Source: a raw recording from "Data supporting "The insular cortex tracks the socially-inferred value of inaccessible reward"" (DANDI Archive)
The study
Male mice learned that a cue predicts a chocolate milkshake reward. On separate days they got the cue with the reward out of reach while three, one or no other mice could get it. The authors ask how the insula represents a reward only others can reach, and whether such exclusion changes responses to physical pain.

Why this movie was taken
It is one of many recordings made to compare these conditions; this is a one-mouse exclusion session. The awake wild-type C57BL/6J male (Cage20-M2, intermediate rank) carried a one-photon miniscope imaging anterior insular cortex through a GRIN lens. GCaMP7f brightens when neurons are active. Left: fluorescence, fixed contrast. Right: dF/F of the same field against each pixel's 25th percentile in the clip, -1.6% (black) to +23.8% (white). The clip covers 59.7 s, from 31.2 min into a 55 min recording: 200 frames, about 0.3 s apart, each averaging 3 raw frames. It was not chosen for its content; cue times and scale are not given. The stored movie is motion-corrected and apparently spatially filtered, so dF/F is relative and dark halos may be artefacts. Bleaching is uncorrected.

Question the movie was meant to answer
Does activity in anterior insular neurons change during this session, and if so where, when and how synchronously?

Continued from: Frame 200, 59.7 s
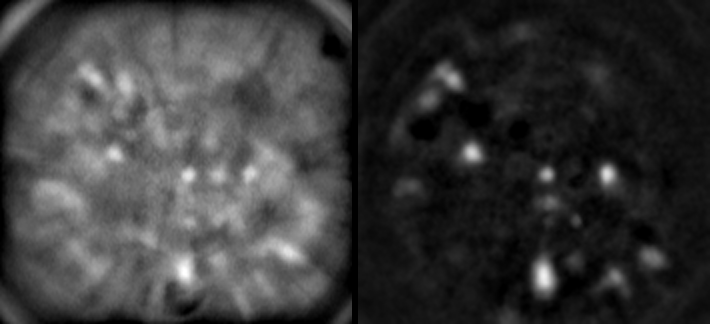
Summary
Anterior insula combines bodily and taste signals with limbic and frontal input. Its neurons' firing admits calcium, which GCaMP7f reports as a fast rise and a slower fade; here even the quickest fades take about two seconds to halve. Over this minute activity passed through a changing, sparse set of cells while most of the field stayed near baseline. A lower-right neuron led at 0 s and an upper-left one from about 4 s, joined by a neighbour near 18 s. An upper-middle cell dominated at 24–26 s, then a small lower-central neuron at 31–34 s. The upper-left neighbour fired again at 34–36 s and the lower-right elongated cell at 37 s. A central group, led by a neuron already active near 8 s, appeared from 39.6 s. The low soma peaked around 47 s, the left-hand neuron held from about 51 to 57 s, and a right-hand cell peaked near 58 s as the low soma strengthened again. Many signals ramped or held for seconds, so repeated firing is more likely than single bursts. Faint processes that brightened with some somata were probably dendrites, most convincingly in the larger central neuron, whose process appeared in both its episodes; other extensions were more likely overlapping cells.

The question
Yes for activity, but synchrony remains unproven. Activity clearly changes within this minute: the strongest cells are different at 0.0, 19.2, 31.2 and 45.3 s, and by 59.7 s a right-hand cell and the left-hand neuron are also bright. Active cells lie across much of the field, with no fixed hot spot; in other work, insular cells active during social contact were likewise intermingled at random [PMC7529241]. Timing is mostly staggered. Small groups overlap at about 8.4, 22.5, 27–28, 29.7 and 39.6 s, but they soon diverge. No one-second window holds more onsets than expected if each cell kept its own timing, and distant cells' rises are uncorrelated on average. That test reliably finds an added group of twelve cells and usually one of eight, but usually misses five, so small ensembles remain possible. Tissue movement stays within a fraction of a cell width. It does not accompany the 22.5, 27 or 39.6 s onsets, though it does coincide with changes at 19.2, 34.5, 40.8 and 59.1 s. One minute cannot represent the session. A minute from this mouse's tone-only session showed no excess synchrony either. Without cue times, nothing here can be tied to exclusion or pain.

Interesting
1. Several neurons stay bright for three seconds or more, and the left-hand one stays near the ceiling from about 51 to 57 s, regaining strength midway. They may fire persistently, perhaps holding information about an event or internal state. I am moderately confident for such plateaus, but less so for slow declines: fades take seconds to halve in every recording I compared, so slow calcium clearance may prolong them. Unclipped traces with spike inference, or electrophysiology, would test it.

2. The same neurons return with different companions. The small central one is active at 0, 42, 51 and 59 s, the larger central one near 8 and 41 s, and one upper-left soma near 18 and 36 s. Cells may join changing ensembles rather than one fixed group. I am confident that they are the same cells, because their positions match closely, but confidence in real ensembles is low because chance could produce the overlaps. Source extraction across the full recording, compared with time-shuffled traces, would test it.

3. By 59.7 s dark spots lie where formerly active cells were, including the upper-left pair, the larger central neuron and the lower-right cell. They probably do not show suppression. These cells were above rest for most of the clip, so a 25th-percentile baseline sits above their resting level. At least two of them, one upper-left cell and the lower-right cell, end close to the quiet levels they had before firing. Confidence is fairly high for those two and lower for the strong upper-left cell, which ends at its lowest level. A baseline from a longer quiet stretch of unfiltered data would test it.

